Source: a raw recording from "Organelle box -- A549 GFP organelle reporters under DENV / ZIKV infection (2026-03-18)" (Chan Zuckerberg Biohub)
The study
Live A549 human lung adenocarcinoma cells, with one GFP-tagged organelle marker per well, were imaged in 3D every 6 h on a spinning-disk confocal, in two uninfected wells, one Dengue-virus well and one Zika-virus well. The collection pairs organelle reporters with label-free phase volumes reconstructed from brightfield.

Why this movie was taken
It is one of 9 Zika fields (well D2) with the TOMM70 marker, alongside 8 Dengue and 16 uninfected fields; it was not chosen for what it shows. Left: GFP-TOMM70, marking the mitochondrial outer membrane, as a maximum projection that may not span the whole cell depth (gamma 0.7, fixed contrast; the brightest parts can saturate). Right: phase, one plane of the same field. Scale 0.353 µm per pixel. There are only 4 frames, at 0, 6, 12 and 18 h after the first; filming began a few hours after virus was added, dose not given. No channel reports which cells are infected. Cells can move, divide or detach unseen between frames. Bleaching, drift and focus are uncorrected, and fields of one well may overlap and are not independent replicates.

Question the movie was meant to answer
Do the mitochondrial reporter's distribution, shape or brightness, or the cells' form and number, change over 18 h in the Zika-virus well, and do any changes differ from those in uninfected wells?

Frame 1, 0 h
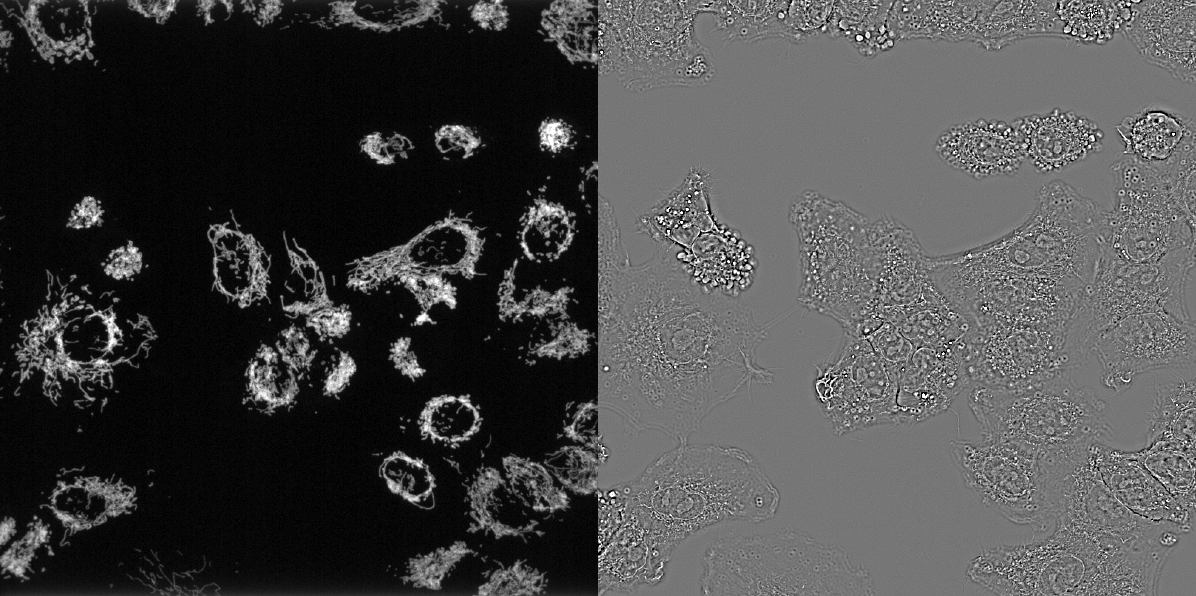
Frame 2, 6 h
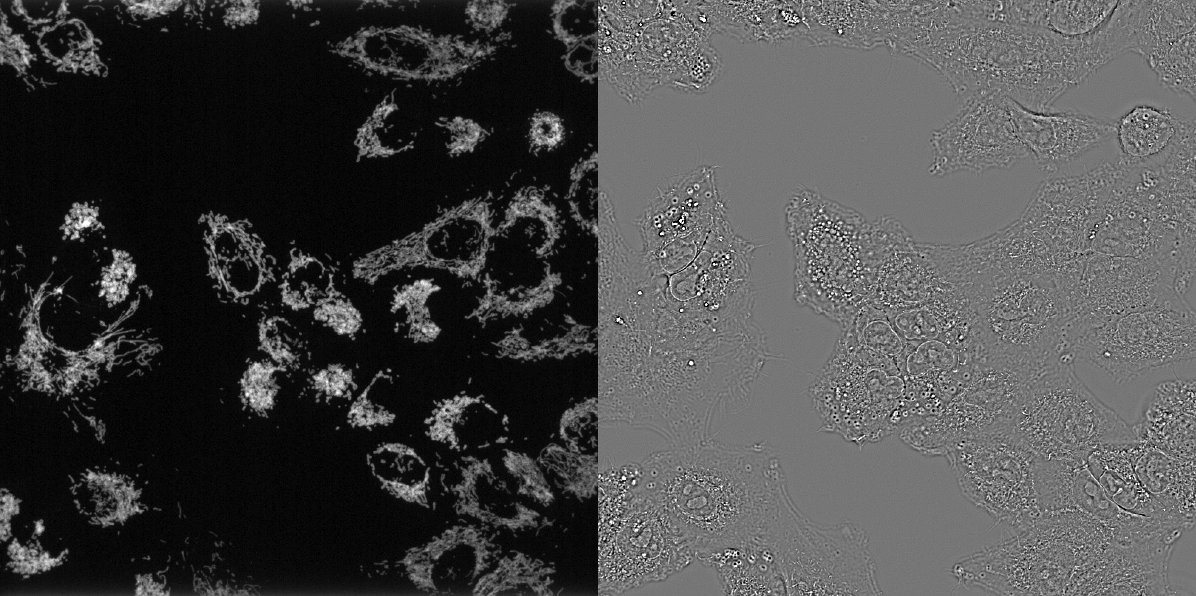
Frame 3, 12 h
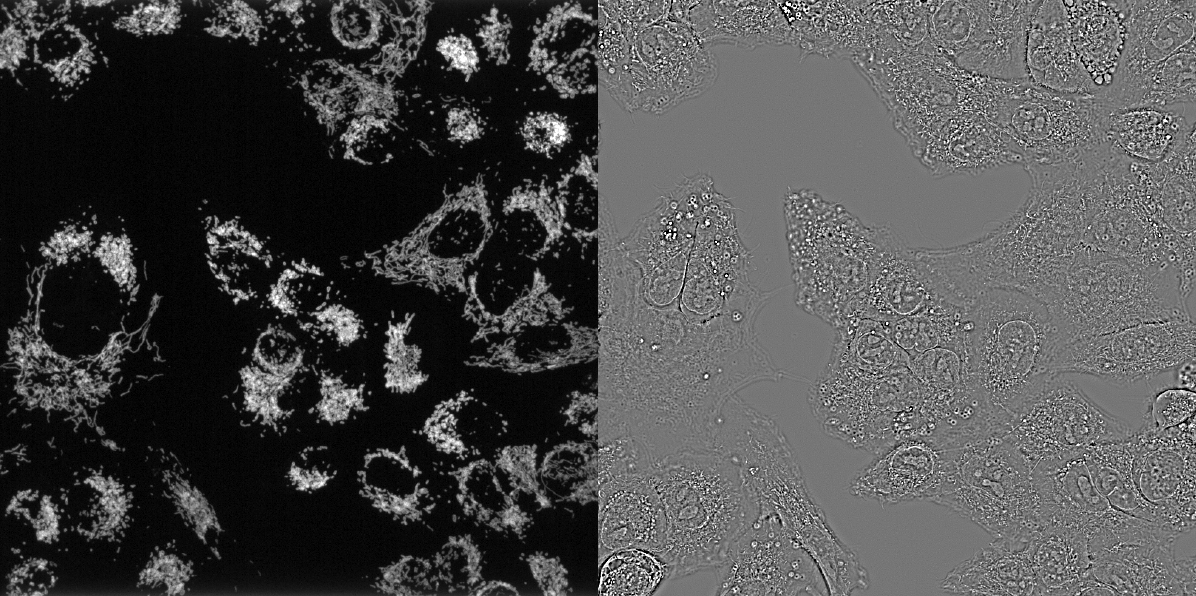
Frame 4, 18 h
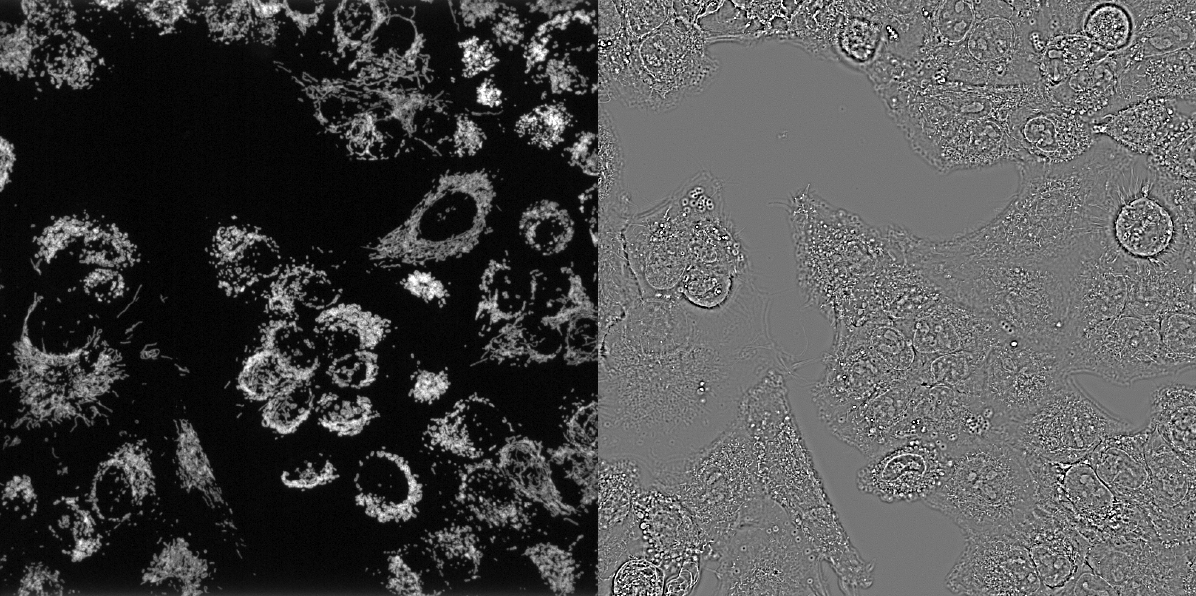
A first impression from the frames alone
Two cells of one island take opposite mitochondrial courses: one fragments in steps without visible division, the other stays networked. The frames show the tip cell with a linked perinuclear ring at 0 and 6 h, separate rods and beads at 12 h, and scattered short pieces at 18 h. It keeps its place and stays spread in every frame. The tapered cell, in the same medium and light, keeps long, linked tubules to 18 h. A shared stress such as light or medium exhaustion should act on both, so a cell-specific cause is more likely. Candidates are infection of one cell only, cell-cycle stage or metabolic state. Infection is unmarked, so a viral cause is a guess.

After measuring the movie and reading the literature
One cell's mitochondria fragment; a nearby cell's stay linked
In a dish exposed to Zika virus, one lung cell that stayed in place lost its linked, thread-like mitochondria to short pieces over 18 hours while a nearby cell kept its threads; other spots in the Zika dish did the same more often than in virus-free dishes, but nothing shows which cells were infected and only one Zika dish exists.

What is seen: one cell, counted once, loses its linked mitochondria. At 0 h they form a cage around the nucleus; by 18 h they are short rods and dots. Objects per 100 px of skeleton go 1.0, 2.0, 4.6, 7.6 and ends 5.2 to 17.9; a fixed circle agrees. The tapered cell hardly changes (ends 8.8 to 9.6), so it is a stable cell and not an opposite course. In phase the tip cell is spread and in place at all four times.

What goes against the reading: at stricter thresholds the dim tapered cell also appears to break up somewhat (2.3 to 3.7; 2.0 to 4.5 objects per 100 px). The tip cell's largest-component share is not monotone. Its skeleton falls 38%, and a projection of limited depth could truncate tubules or show vertical ones as dots; that could exaggerate the change. Flat sharpness and a signal loss of only about 14% make defocus and bleaching poor explanations.

The pair is a simplification. The tip cell's neighbour and another ring cell also lose long tubules, and the tip cell is more granular than the tapered cell from 6 h.

Tests that cannot be run: no infection marker, one Zika well, no finer time steps. A test that could be run compares locations, not tracked cells, and was set up after the finding. Of sites networked at 0 h, a threefold rise to at least 4 objects per 100 px occurred in 11 of 33 Zika, 2 of 21 Dengue and 1 of 39 uninfected sites. Two other thresholds agree (8/34 v 2/45; 15/28 v 0/35); the strictest does not separate clearly (4/14 v 3/20), nor does a simple cut at 5 (5/33 v 3/39). Mixed fragmented and networked cells are present in all three uninfected fields. Hand measurement of 8 uninfected cells, in two fields, says little, because only one began networked.

The first reader inferred a cell-specific cause because a shared stress should affect both cells. That does not follow: cells differ in sensitivity, and several cells in this field shift together. An association with the Zika well is suggested, and infection is now the leading explanation at about even odds, but virus cannot be separated from well. Published work already shows fragmentation scaling with Zika protein per cell in neural cells, and in RPE and trophoblast cells; Dengue protease fragments A549 mitochondria; G2 cells fragment without virus. The record reports no result. What is left as new is a live sequence in an unlabelled A549 cell. Staining for envelope or dsRNA after the last frame would decide the cause.

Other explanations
1) Cell-intrinsic variation (cell-cycle, metabolic or granule-laden state), about 35%. For: uninfected A549 fields hold both states; uninfected cells remodel, mostly becoming more linked (6.4 to 2.8; 6.35 to 3.5; 4.4 to 3.3), one 2.5 to 4.1 by 12 h; the tip cell was more granular than the tapered cell by 6 h. Against: 1 of 39 uninfected networked sites rose threefold to 4 or more.
2) Well-level non-viral stress (medium, density, light) with unequal sensitivity, about 12%. The first reader's argument that a shared stress should act on both cells fails because cells differ in sensitivity. For: only one Zika well; several cells in the field shift together. Against: uninfected wells imaged the same way trend less; not separable here.
3) Artefact, unseen mitosis, swapped cell, or limited-depth projection making most of the change, about 3%. Against; the neighbouring rods and dots are plainly separate in the images.

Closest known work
NEAREST: PMC7785723 (opened, passages). Zika, human neural stem cells and SNB-19, fixed at 24 h: short rods and swollen puncta in infected cells, increasing with viral NS1 per cell. Same appearance and cell-to-cell difference; differs in cell type, fixation and having an infection stain. Left as new: only a per-cell live sequence in A549, without infection label.
PMC4696832 (opened, passages): Dengue in A549; viral protease cleaves mitofusins; A549 cells expressing the protease have short/fragmented mitochondria. Same cell line, other virus.
PMC7381349 (opened, passages): Zika in RPE cells at 48 h, more fragmentation; notes that flavivirus reports disagree on fission versus fusion.
PMC10539660 (opened, passages): Zika in JEG-3, round and shortened mitochondria from 4 h, NS4A implicated; cites elongation in another cell type.
PMC7993880 (opened, passages): uninfected A549 mitochondria are markedly heterogeneous, tubular and swollen forms within cells.
PMC3542011 (opened, abstract passage): fragmentation in G2 before mitosis; supports a cell-cycle rival.
PMC9640912 (not opened): live single-cell ER reporter in Dengue infection.

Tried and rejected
Whole-field weighted component length: dense cells merge in projection. Tile short-piece fractions: medians 0 to 18 h 0.045 to 0.095 and 0.043 to 0.075 (Zika), 0.054 to 0.081 (Dengue), 0.051 to 0.068, 0.069 to 0.086, 0.063 to 0.064 (uninfected); overlapping, no test made. Sliding-window maxima: an uninfected field reaches 13.3, driven by sparse regions. Overlapping-window counts: not independent, replaced by disjoint sites; no p-value given because sites share one well. Reverse change (5 or more to under 3), standard threshold: 5 of 10 uninfected sites, 0 of 3 Zika, 0 of 1 Dengue: too few to use, and falls at stricter thresholds. Phase registration 12 to 18 h gave an impossible 238 px shift, ignored. Cell-cycle state cannot be read from four frames. Remaining movies could not be opened (limit of five used).

